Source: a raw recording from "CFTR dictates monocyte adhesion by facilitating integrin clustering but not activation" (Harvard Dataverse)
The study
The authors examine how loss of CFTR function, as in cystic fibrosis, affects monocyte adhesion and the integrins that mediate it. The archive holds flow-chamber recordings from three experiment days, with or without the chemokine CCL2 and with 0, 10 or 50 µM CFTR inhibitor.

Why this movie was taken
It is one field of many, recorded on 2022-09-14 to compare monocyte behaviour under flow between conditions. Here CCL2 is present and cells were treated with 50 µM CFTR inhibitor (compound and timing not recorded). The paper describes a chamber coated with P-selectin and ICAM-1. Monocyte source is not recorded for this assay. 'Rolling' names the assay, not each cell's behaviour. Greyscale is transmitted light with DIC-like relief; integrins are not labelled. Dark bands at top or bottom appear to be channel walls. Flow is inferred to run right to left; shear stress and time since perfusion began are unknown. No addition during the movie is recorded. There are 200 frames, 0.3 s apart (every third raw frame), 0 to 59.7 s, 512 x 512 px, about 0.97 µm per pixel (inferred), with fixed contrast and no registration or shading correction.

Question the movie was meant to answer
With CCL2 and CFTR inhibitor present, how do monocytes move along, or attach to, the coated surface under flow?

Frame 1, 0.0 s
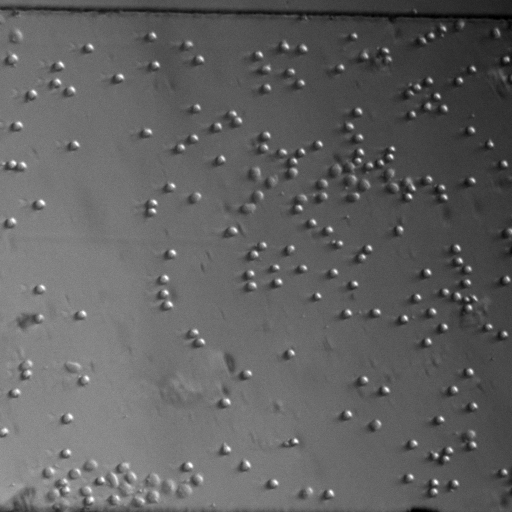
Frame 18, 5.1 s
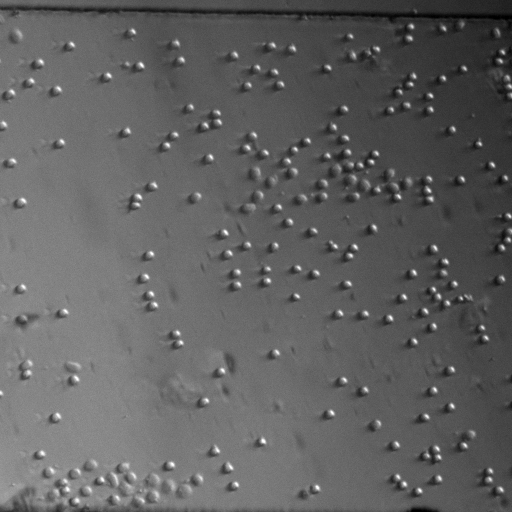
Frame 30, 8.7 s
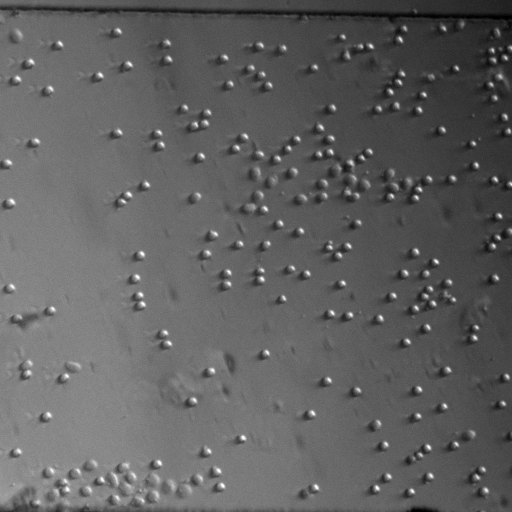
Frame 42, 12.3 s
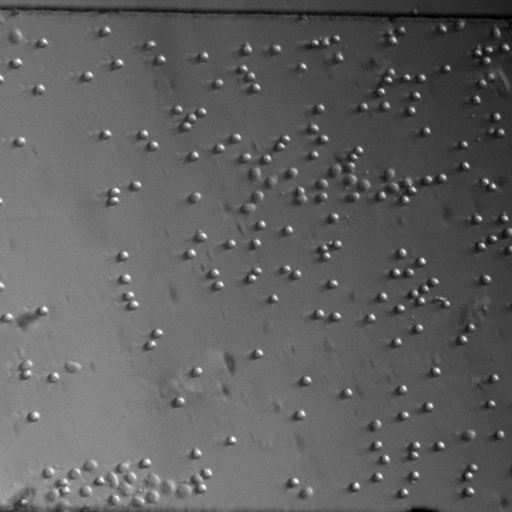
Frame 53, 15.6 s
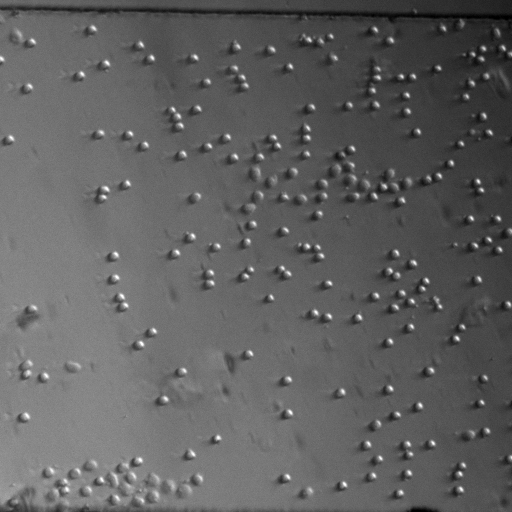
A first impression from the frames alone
Arrest is stalled: about 50 cells are firmly attached, yet no roller joins them in a minute although roller numbers rise. Seen: the attached set is nearly the same at 0 and 59.7 s, rollers increase by about a third, and none stops for good. Inference: with well over 100 rollers watched for about 60 s (more than 6000 cell-seconds) and no lasting arrest, the rule of three puts the arrest hazard below about 0.0005 per s per roller. At that ceiling, 150 rollers would need roughly 10 min or more to yield 50 arrested cells. The attached cells may therefore have stopped earlier under different conditions (slow or paused flow, fresher chemokine or coating, less inhibitor exposure), or they may be a distinct responsive subset. An end-point count of adherent cells would then report history and not the current integrin response.

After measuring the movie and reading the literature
Stuck cells stay; no roller joins them
For one minute at least 46 white blood cells stay fixed to the chamber floor while 150 or more roll past and none is seen to stop for good, so most of the stuck cells were probably laid down before the film began.

What cannot be tested comes first. The age and cause of the attached cells need a recording from first perfusion, and a CFTR effect needs CCL2 without inhibitor; neither was available.

Monocytes rolling on P-selectin are expected to stop when a chemokine switches on their integrins. In this field that step is not seen. At least 46 whole cells are attached throughout, after removing 4 debris sites and 1 duplicate from 51; the independent count is 54 then 53 static objects. Tracked rollers rise from 150 to 188 per window at a steady 2.6 um/s. None stops for good: 0 events in 8,674 roller-seconds, and the 3 flagged new sites are not rolled-in cells. The position test recovered 39 of 40 pasted arrests. Sampling every 0.3 s cannot hide a ten-second stop; stops in the last 10 s or touching an attached cell could be missed.

The other CCL2 plus inhibitor field agrees: no verified new arrest, with 3 edge sites not inspected. The no-CCL2 fields limit the claim. Field 5, with inhibitor, gains many arrests (184 flagged sites, 43 tracked), and one cell in NA field 3 stands still for the last 15 s or so. Absence of new arrests is therefore not a CCL2 signature. Attached whole cells are, however, nearly absent in NA field 1 and NA plus inhibitor field 3.

That the attached cells predate the movie is obvious; that they arose under different conditions is likely but inferred. About three quarters lie in two bands, while rollers never put more than 32% in their best two bands. Attached cells have weaker relief than nearby rollers in 47 of 51 cases. Median roller speed is not lower beside them, although slow rollers are slightly commoner there, 5-6% against 3-4%. The two patches are not independent cells, so the banding is suggestive, not proof.

'Stalled' depends on perfusion time. The bound is 3.5e-4 per roller-second here and 1.3e-4 with both CCL2 fields. Fifty cells would need about 15 or 35-40 minutes, longer than the reader's 10. A long steady trickle therefore remains possible. An early responsive subset, a flow pause, and an earlier sample in the chamber also fit.

The source paper could not be opened; the abstract does not mention arrest timing. The nearest paper opened, PMC3656870, reports CCL2-triggered adhesion within about 100 ms in AFM, so early arrest with later persistent rolling would be ordinary. What remains is a modest caution: in these two fields an adherent count reflects events before the film.

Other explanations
These overlap, so they do not sum to 100%.
1. Responsive subset arrests early or upstream and the rest keep rolling (about 30%). For: whole attached cells are many in both CCL2 fields; montages of static blobs in NA field 1 and NA + inhibitor field 3 are nearly all debris, with only about 1-3 cell-like objects each. Against: new cells keep entering, and banding is not predicted. Not testable here.
2. Paused or slow flow, a loading stream, or an earlier sample in the same chamber (about 35%). For: flow-aligned bands. Against: no record of either. Not testable here.
3. Slow steady hazard over a long perfusion (about 25%). For: zero in one minute does not exclude it. Against: banding.
4. Coating patches that are still sticky (about 5-8%). For: the small excess of slow rollers next to attached cells. Against: no arrest and no lower median speed there.
5. Detection failure (below 3%). Against: 39 of 40 synthetic stops found.
6. CFTR inhibition causes the lack of arrest: not testable, no CCL2-without-inhibitor movie. Against: inhibitor-labelled field 5 arrests readily.

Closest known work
Nearest opened: PMC3656870 (passages). THP-1 monocytic cells adhere within about 100 ms to co-immobilised MCP-1/CCL2 and VCAM-1 in AFM. Same: CCL2-triggered fast monocyte adhesion. Different: alpha4beta1/VCAM-1, no flow, no arrest rate.
PMC3392659 (passages): review of chemokine, selectin and calcium control of neutrophil rolling-to-arrest. Different: no measured stalled hazard.
PMC13685610 (part): follow-up citing the source; says clustering is needed for rolling-to-adhesion. Flow assay not found in the part read.
PMC11760921 (source): could not be opened.
What is left as new: only the measurement that, in these two fields, the attached pool is not growing while rollers pass.

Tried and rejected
Drift, brightness change, splicing (none). New sites in the main movie (debris or particles). 'Lost' sites: 6 flagged; of these three were viewed and are particles or wall marks, and three were not viewed individually, while the whole-cell count stays 54 to 53. Flow slowing (none). Focus or lighting gradient as cause of flatter relief (the difference persists against nearby rollers). Track-only counting (insufficient; replaced by site test and synthetic arrests). The 184 in field 5 is flagged sites, not proven cells, and may include slow creepers and particles; rollers there are slower (1.27-1.44 um/s). Sampling: every third raw frame (0.3 s) cannot hide or create a stop of 10 s or more; the 60 s excerpt is the real limit. Median images were used only to count static objects and were backed by per-frame tests.

